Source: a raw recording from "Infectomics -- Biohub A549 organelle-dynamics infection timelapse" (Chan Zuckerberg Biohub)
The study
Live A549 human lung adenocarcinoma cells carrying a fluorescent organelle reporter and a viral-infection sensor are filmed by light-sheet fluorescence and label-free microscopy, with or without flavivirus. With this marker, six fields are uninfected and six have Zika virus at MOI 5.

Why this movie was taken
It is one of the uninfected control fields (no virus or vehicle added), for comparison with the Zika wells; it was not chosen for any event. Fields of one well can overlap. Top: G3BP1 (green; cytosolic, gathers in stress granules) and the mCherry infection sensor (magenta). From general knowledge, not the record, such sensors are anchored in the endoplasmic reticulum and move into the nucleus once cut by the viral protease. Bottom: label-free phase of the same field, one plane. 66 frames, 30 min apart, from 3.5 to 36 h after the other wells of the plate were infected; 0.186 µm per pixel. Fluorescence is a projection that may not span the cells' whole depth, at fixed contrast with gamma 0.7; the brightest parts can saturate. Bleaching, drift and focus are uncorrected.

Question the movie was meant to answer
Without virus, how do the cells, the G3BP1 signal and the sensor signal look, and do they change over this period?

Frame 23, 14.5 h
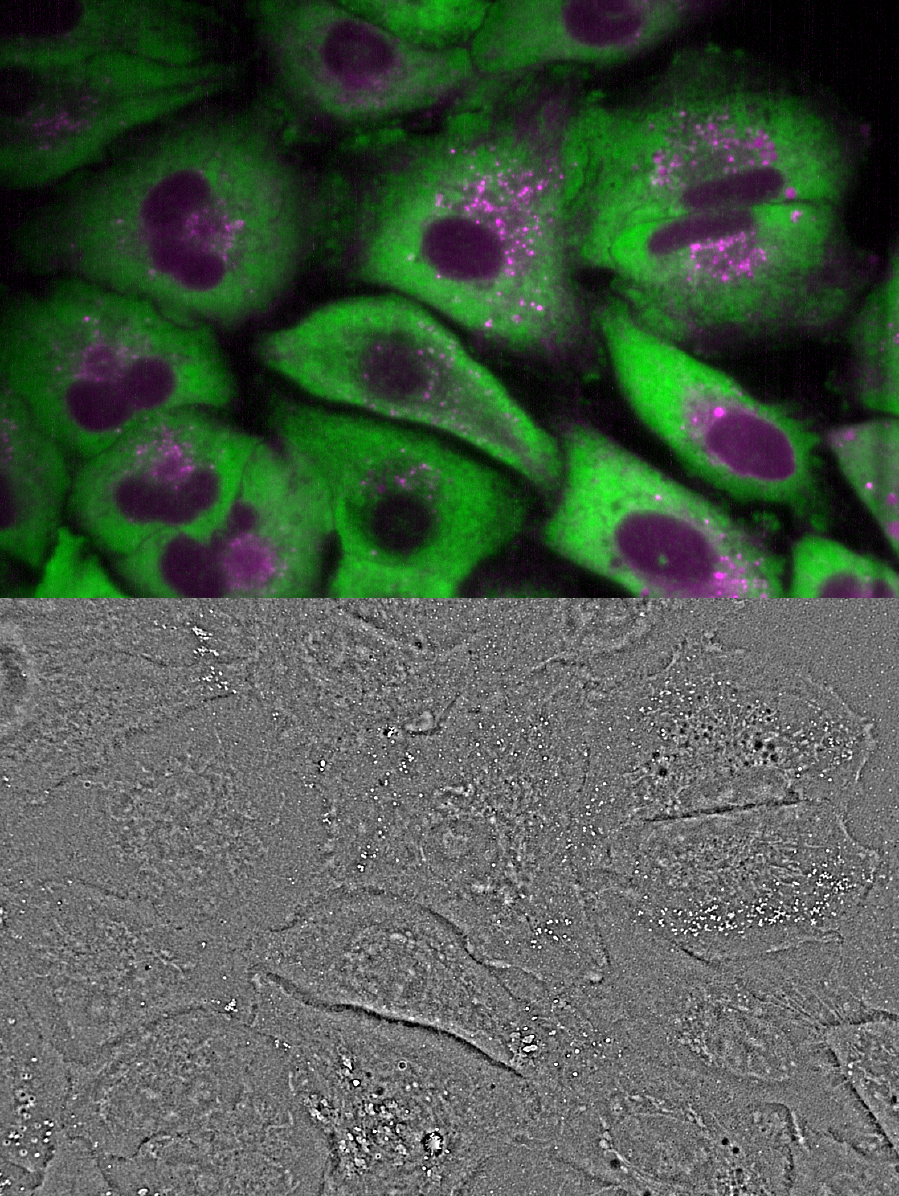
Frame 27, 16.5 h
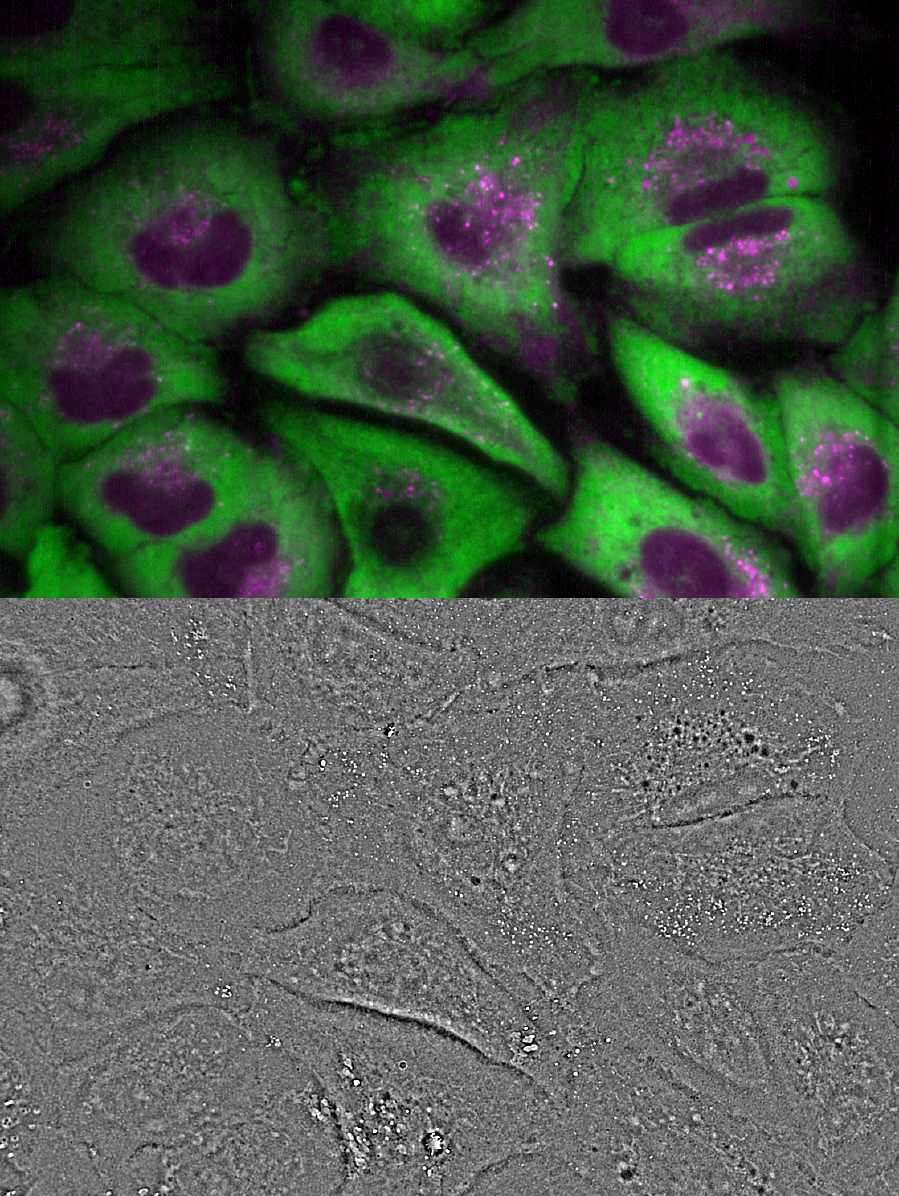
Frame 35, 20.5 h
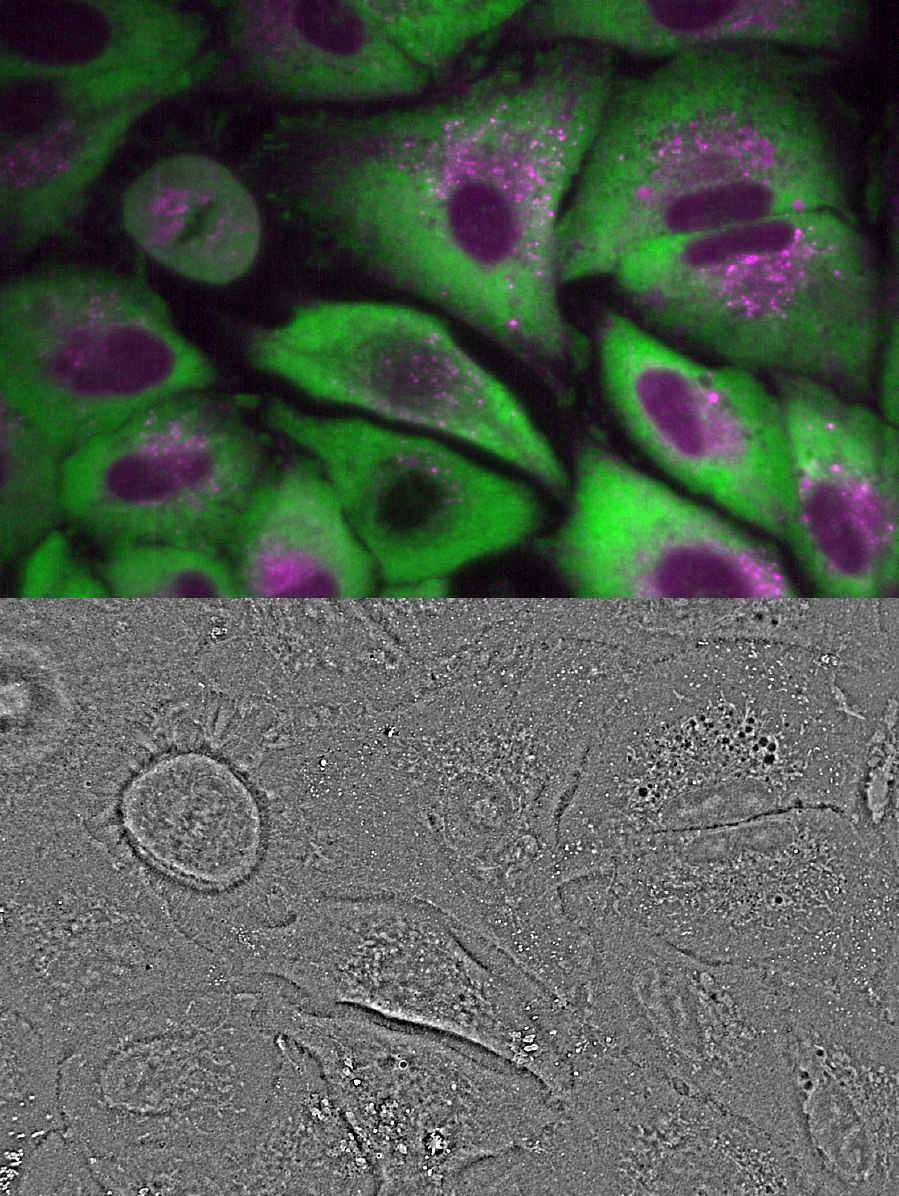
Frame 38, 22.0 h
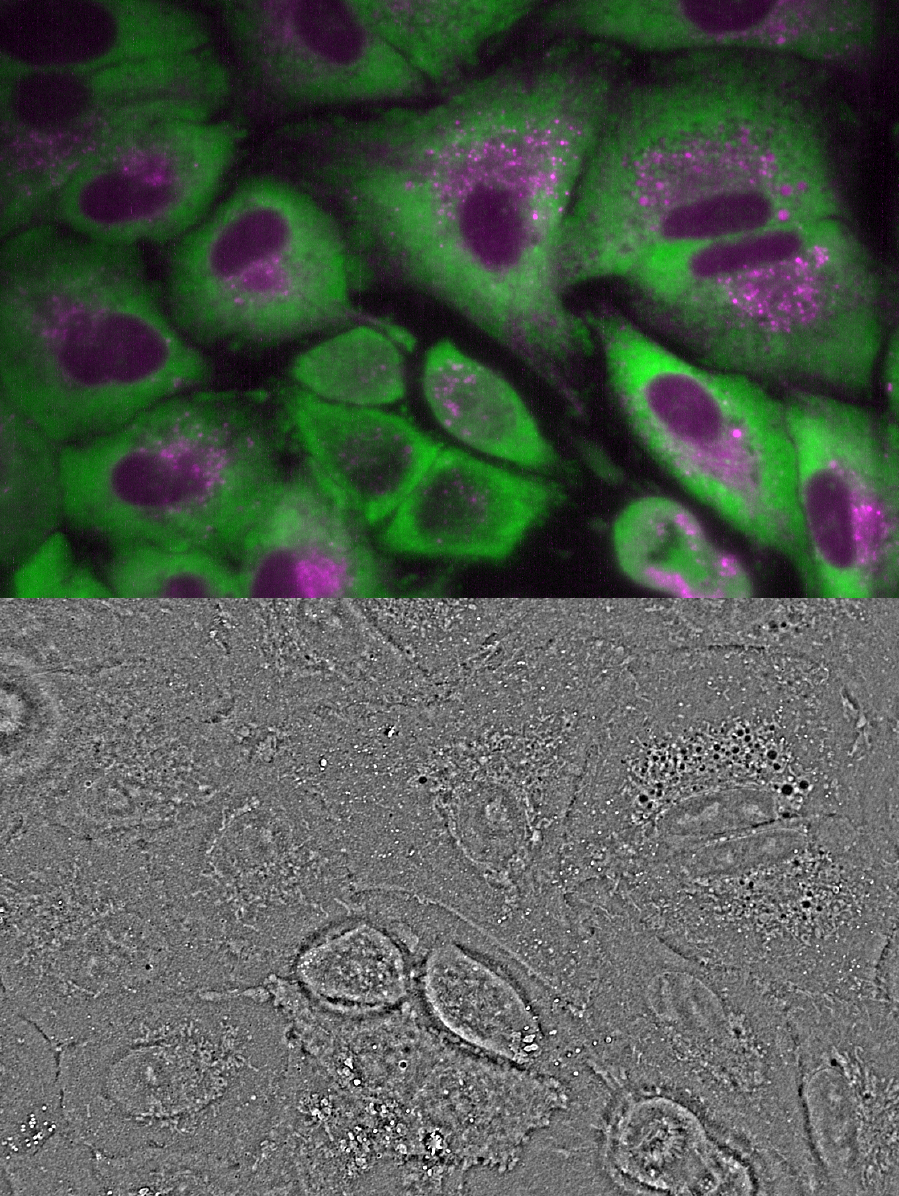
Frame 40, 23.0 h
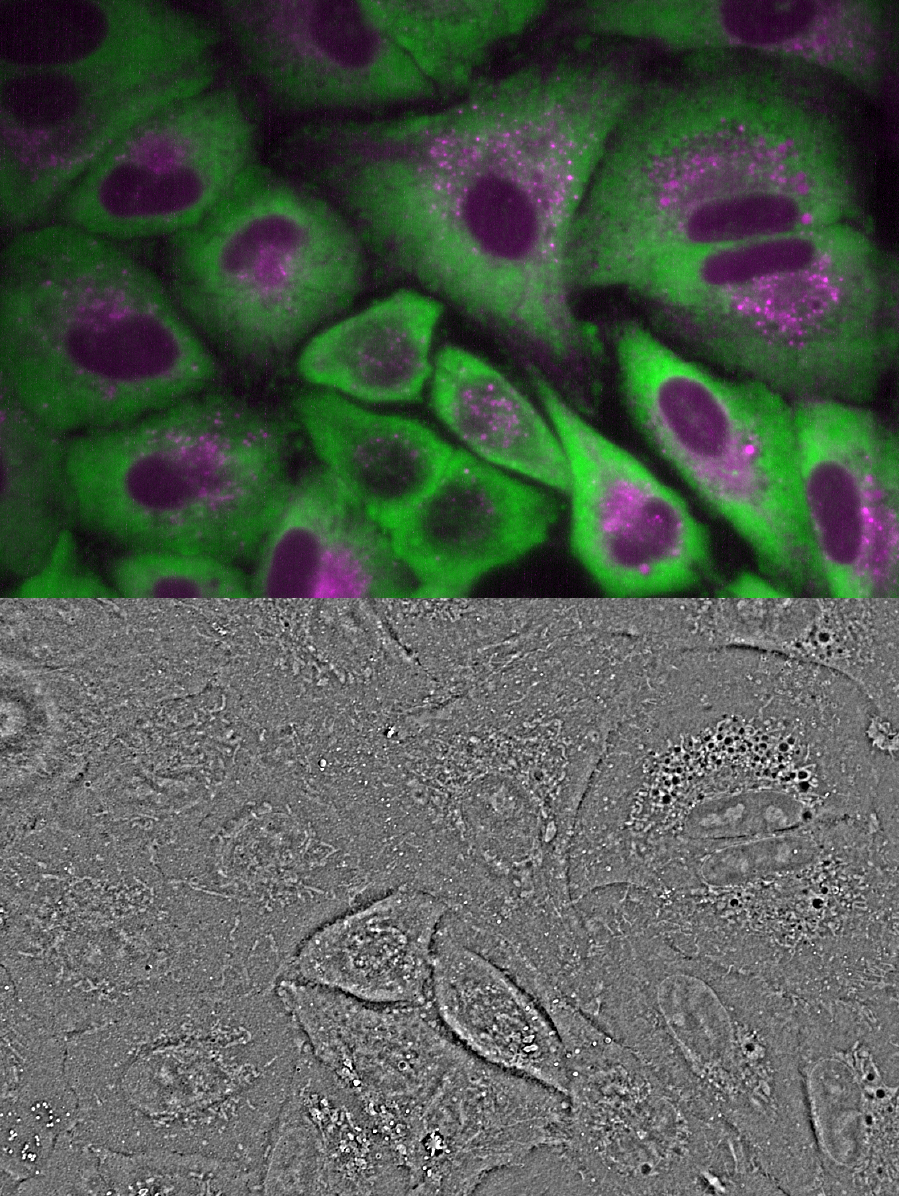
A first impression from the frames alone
One large sensor body and the juxtanuclear haze move from one end of the nucleus to the other: a polarity reversal in a stationary interphase cell. Seen: from 14.5 to 19 h a single outstanding sensor body sits on the nuclear side facing the inner sister. It lies beside the nucleus at 20-21 h and beyond the opposite end from about 24.5 h, and is still there at 36 h. The hazy sensor zone makes the same switch, lying partly over the nucleus near 16.5-17 h and settling at the far end by 22 h. The cell keeps its long axis throughout. Inference: the centrosome-Golgi-endolysosome territory passes around or over the nucleus, so the cell reverses internal polarity without turning. The body may be one endolysosome or autolysosome that lasts 20 h. The notes treated the 16.5 h haze as a local event and did not follow the reversal. Sameness of the body between frames is likely but not proven.

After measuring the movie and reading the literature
Nucleus slides past its organelle cluster, flipping sides
In one freshly divided, uninfected lung cancer cell, the nucleus moved along the cell past an almost stationary red haze, probably an organelle cluster, within about three hours, leaving the haze on its opposite side for the rest of the film.

First, what is missing. Movement relative to the cell's own ends was not measured, because outlines could not be segmented. No centrosome, Golgi or lysosome marker exists. The idea that the nucleus is generally the mover came out against: among 13 flagged large swings in 60 control tracks, the haze moved farther in 10.

What is seen, in one cell: an elongated daughter emerges at about 13.5 h. By 14.5 h it has a bright red body and a hazy sensor zone at the upper-left end of its nucleus. By 21 h both lie towards the lower-right end, and they stay on that side to 36 h. The haze bearing changes gradually: 145 degrees at 18 h, 92 at 19 h, 29 at 20 h, about zero from 21 h. The bright body is found in 39 of 44 frames from 23 to 66 and without a gap in frames 27-45. A single body through the passage is likely; a single body for 20 h is not proven.

The first reading needs correcting for this cell. Between 18 and 21 h the nucleus moved about 15 um along the axis while the haze stayed within about 2 um. So the nucleus moved past the haze, rather than the haze round a fixed nucleus. The haze measurement is tied to a ring around the nucleus and several nuclear centres were set by hand, so this is a good but not independent result. The cell is not stationary: its nucleus then drifts about 23 um back, with the haze in front. The nuclear axis stays within about 16 degrees in frames 30-36, which argues against rotation carrying the haze.

Could the data processing produce it? A single projection cannot say whether nucleus passes over or under the haze, and part of the depth may be missing. It is unlikely to invent a gradual passage shared by nucleus, haze and a separate granule. Thirty-minute sampling hides fast events. Drift corrections are small here.

Repeats: two other cells make an end-to-end switch by eye, in 2 of 4 other control movies. One is a young daughter, with nucleus moving more than haze (11.9 vs 3.1 um); in the other the haze moved more (22.4 vs 8.1 um). In the one Zika movie 0 of 11 tracks was flagged, too few to interpret.

The record does not mention it. Nearest is PMC3972233, where nuclei of patterned glioma cells usually reverse before the centrosome. What is left is a spontaneous A549 example, ordinary in kind, and a reminder that haze position relative to the nucleus can flip without virus.

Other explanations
1. The haze actively travels round a nucleus that stays put (first reader's reading): about 12% for this cell. Against: axial shift 18-21 h about 0.3 um for haze, about 15 um for nucleus. For: haze moved farther in 10 of 13 flagged tracks; cell-frame motion was not measured.
2. Nuclear rotation carries the haze: about 3%. Against: ellipse axis varies by about 16 deg in frames 30-36 while the haze passes through intermediate bearings. Limits: ellipse cannot show a 180-degree flip between frames, and nuclear texture was not tracked.
3. Projection, focus or drift artefact: about 3%. Against: gradual over several frames, nucleus and separate granule shift too, small frame shifts. Limits: no raw z-stack.
4. Different bodies at each position: about 30% for the whole 14.5-36 h, about 10% for frames 27-45.
5. One haze pool disperses while another forms: about 5%. Against: intermediate flank positions at 18.5-19.5 h.

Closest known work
NEAREST, PMC3972233 (opened by passages): glioma cells made bipolar on patterns; nucleus usually changes direction before the centrosome, and the centrosome is found in front or behind. Same: nucleus-first change in an elongated cell. Differs: glioma, patterns, marked centrosome, repeated oscillation, lag of minutes. It also cites a stationary centrosome with a moving nucleus in wound-edge fibroblasts.
PMC8963884 (opened by passages): RPE1 Nucleus-Golgi axis reorients in about 3 h on local Cdc42 activation. Same: time scale, axis reorientation. Differs: induced, 90-degree start, marked Golgi.
PMC9179490 (opened by passages): Dictyostelium turns; nucleus stays nearly put, centrosome repositions. Opposite mover.
PMC6373915 (opened by passages): nucleus-Golgi vector in fibroblasts; angles apolar, so 180-degree flips are not scored.
PMC4079688 (opened): correction to the glioma paper.
PMC7290758 (not opened, opening only): Golgi-centrosome arrangement in the cell cycle.
LEFT AS NEW: only one clear spontaneous example in unpatterned, uninfected A549 daughters.

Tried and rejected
Call budget is used up, so these missing tests could not be run: cell-tip tracking, nuclear-texture tracking, hand review of all 13 flags, post-division versus other cells. Nuclear mask 1 merged haze with nucleus; mask 2 failed at some frames, notably 27 and 37, so centres for frames 22-38 in a check are by hand from a check. Automatic cell outlines leaked or collapsed. Phase drift check gives near-zero shifts probably because of a fixed pattern, so not relied on. First script failed on import. The right-hand neighbour in the main movie was flagged (179 deg, frames 28-40; haze 11.3 vs nucleus 4.9 um) but is near the edge and not counted as an end-to-end repeat.

